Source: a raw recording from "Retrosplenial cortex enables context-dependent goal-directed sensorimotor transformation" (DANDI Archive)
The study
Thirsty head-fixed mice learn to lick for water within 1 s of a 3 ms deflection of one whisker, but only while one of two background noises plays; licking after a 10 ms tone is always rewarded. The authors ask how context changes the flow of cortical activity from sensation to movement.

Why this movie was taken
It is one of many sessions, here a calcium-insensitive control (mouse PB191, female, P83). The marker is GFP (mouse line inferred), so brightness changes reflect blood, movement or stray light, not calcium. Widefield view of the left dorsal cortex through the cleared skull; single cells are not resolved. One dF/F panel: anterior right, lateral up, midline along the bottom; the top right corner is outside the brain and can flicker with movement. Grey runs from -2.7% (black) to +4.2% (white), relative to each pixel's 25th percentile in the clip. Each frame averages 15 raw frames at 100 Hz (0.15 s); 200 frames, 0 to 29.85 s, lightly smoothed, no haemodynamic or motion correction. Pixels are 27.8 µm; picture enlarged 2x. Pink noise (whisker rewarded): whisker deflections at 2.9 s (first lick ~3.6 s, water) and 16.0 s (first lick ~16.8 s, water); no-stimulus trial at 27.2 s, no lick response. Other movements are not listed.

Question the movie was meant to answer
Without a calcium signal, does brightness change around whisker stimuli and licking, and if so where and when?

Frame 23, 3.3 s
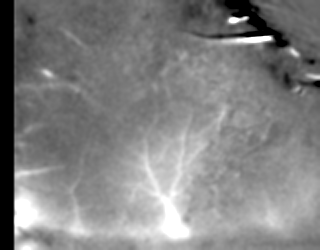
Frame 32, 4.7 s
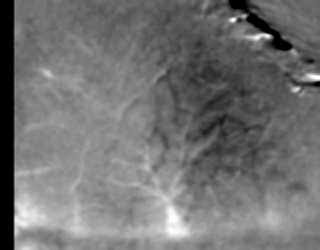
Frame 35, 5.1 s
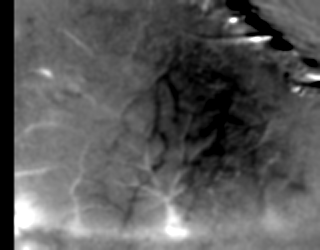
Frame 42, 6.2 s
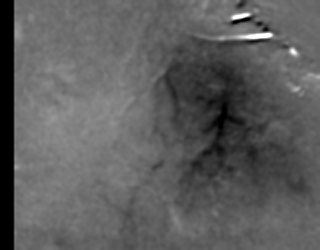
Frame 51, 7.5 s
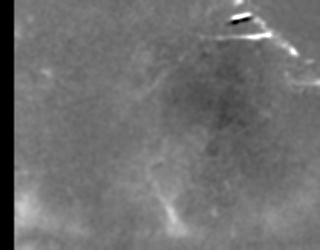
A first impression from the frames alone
Separate medial and posterior vessels brighten together before licking in both whisker trials. Seen: around 3.3 s and from 16.2 to 17.4 s the trunk brightens together with a separate vertical vessel nearer the posterior midline and with streaks at the posterior edge. The onset precedes the first detected lick in both trials. Weaker versions occur near 7.7 and 10.9 s with no listed stimulus. Established: ordinary functional hyperaemia is slower and should add absorption. Inference: vessels that look unconnected within the view but change together suggest a shared downstream cause, such as sinus pressure or emptying of dural or bridging veins. Coherent displacement must contribute to some degree.

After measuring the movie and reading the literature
Midline veins brighten together as the mouse moves
In two mice whose fluorescence does not report nerve activity, veins near the brain's midline brightened in all 8 independently tested lick responses, about when the animal began to move; in one of the mice four separate vessel regions rose within 0.15 s in 5 of 5 responses, probably because they briefly held less blood, though this was not measured.

Not measured: vein diameter, absorption, pressure and muscle activity. The cause below is therefore inferred, and axial movement of the brain remains possible.

Blood absorbs the light that excites GFP, so a vein that loses blood should look brighter. In mouse PB191 a midline trunk, a posterior patch, a separate vertical vessel and a posterior streak rise together in 5 of 5 lick events in two movies, with half-rise times 0.04-0.14 s apart. Each value is an average of 0.15 s, so shorter delays would be hidden. A pattern learned from one event and scored on another exceeds the null 95th percentile in 8 of 8 lick events from three GFP movies of two mice. Two further movies have one lick event each and give no independent test; a third may contain calcium signal.

The rise precedes the detected lick by about half a second but not movement: the window edge has shifted in the same frame or two frames earlier. One of eight no-lick trials clearly shows it and one is mixed; edge movement accompanied both. So it goes with movement and not with the whisker stimulus, reward or licking alone.

Is it only displacement? Ridges on the vessels are symmetric (0.97-1.00), where a simulated shift gives 0.08. The real displaced control worked on two of four segments in frame 52 and failed in frame 89, so this test is supportive and not decisive. More telling, a vein branch changes in 7 of 7 difference images while an artery-like vessel 14 pixels away on the same row has no consistent ridge, and lateral cortex dims in four of six onset images. Uniform stray light or a single focus change does not easily do that. Against me, a broad medial brightening accompanies the vessels, the one-frame reversal at 17.55 s includes a whole-field drop, and such a full reversal occurs in only 1 of 5 events.

Eyre et al. report an early haemoglobin fall in draining and meningeal veins at locomotion onset (PMC11931294). Gao and Drew report dural constriction but slow pial vein dilation in locomotion (PMC4181491), which makes bridging or dural vessels likelier than ordinary pial veins. What is left as new is the lick task and the joint rise of several vessels, in one mouse. A shared downstream pressure change fits, but running was not recorded and this may be the known effect.

The source passages read do not mention it; its GFP supplement could not be viewed. Decisive tests: 100 Hz motion-corrected frames, a second wavelength, vein diameter, and EMG or intracranial pressure.

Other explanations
1. Axial displacement, defocus or a change in layer thickness over the veins (~20%): gives even ridges, so test 1 does not exclude it. Against: vein-only ridges 14 px from an artery-like vessel with none. For: edge motion is always present, and vessels at different depth could respond differently.
2. Sideways displacement alone (~7%): real (bipolar PC2, 14% of fine-scale variance), but the ridges are even. The gradient regression is not evidence, since it failed on displaced frames (R2 0.04); the real displaced control was only partly successful.
3. Stray or occluded light (~7%): the posterior-lateral corner darkens by about 2% in frame 23-25 and 111-117 and the one-frame reversal includes a whole-field drop of 0.97%. Uniform added light cannot brighten veins while lateral cortex dims; uneven light should not follow branches.
4. Neural activity (<1%) in GFP mice; not excluded in the GCaMP movies, which are not counted.
5. Active constriction instead of passive emptying: a sub-case of the leading explanation, not separable here.

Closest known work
Nearest: PMC11931294 (Eyre et al. 2025; opened). Large veins draining to the sagittal sinus, and meningeal veins, lose haemoglobin immediately at locomotion onset (minima -2.8% and -4.0%), before the arterial rise. Same: midline draining veins, awake head-fixed mouse, movement onset, early fall. Differs: locomotion, reflectance spectroscopy, one draining vein per view. It also says that Zhang et al. saw sharp constrictions of veins near the sinus (that paper not opened).
PMC4181491 (Gao and Drew abstract; opened): most dural vessels constrict in locomotion (29 vessels, -11.2%), but all pial vessels dilate, veins slowly (+6.6%). The last point counts against simple pial vein emptying; dural or bridging vessels fit better.
PMC12119086 (passages opened): GFP brightness changes from haemodynamic occlusion; licking and chewing strongly move the brain, which supports the displacement rivals. No midline veins in passages read.
PMC8802326 (not opened): facial and body motion drive haemodynamic signals.
Left as new: lick responses in place of locomotion, and several separate midline vessels rising within one 0.15 s frame (5 of 5 events, one mouse).

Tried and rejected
My earlier count of 10 of 10 lick events used trunk regions chosen on one event per movie; replaced by scoring with a pattern from a different event, 8 of 8 in GFP movies with more than one lick event.
My earlier claim that veins in general darken again within 0.15 s: dropped, 1 of 5 full reversals.
Gradient regression as a motion test: failed on displaced frames, replaced by the profile test, whose real displaced control was only partly successful.
Lag correlation: peak at 0 in the main movie, but trunk one frame ahead of the edge in 175, broad or weak elsewhere; no fixed order claimed.
'Before licking' as before movement: rejected.
All searches were used; the full Gao and Drew paper and work on abdominal pressure and brain motion were not found.
Processing: 15-frame averaging limits synchrony to 0.15 s and could hide vessel-to-vessel delays; the per-pixel percentile offset and clipping affect size, not timing; without motion correction dF/F turns displacement of dark vessels into apparent brightness change; the 30 s excerpts give few events. Averaging or excerpting cannot create a repeated vessel pattern.

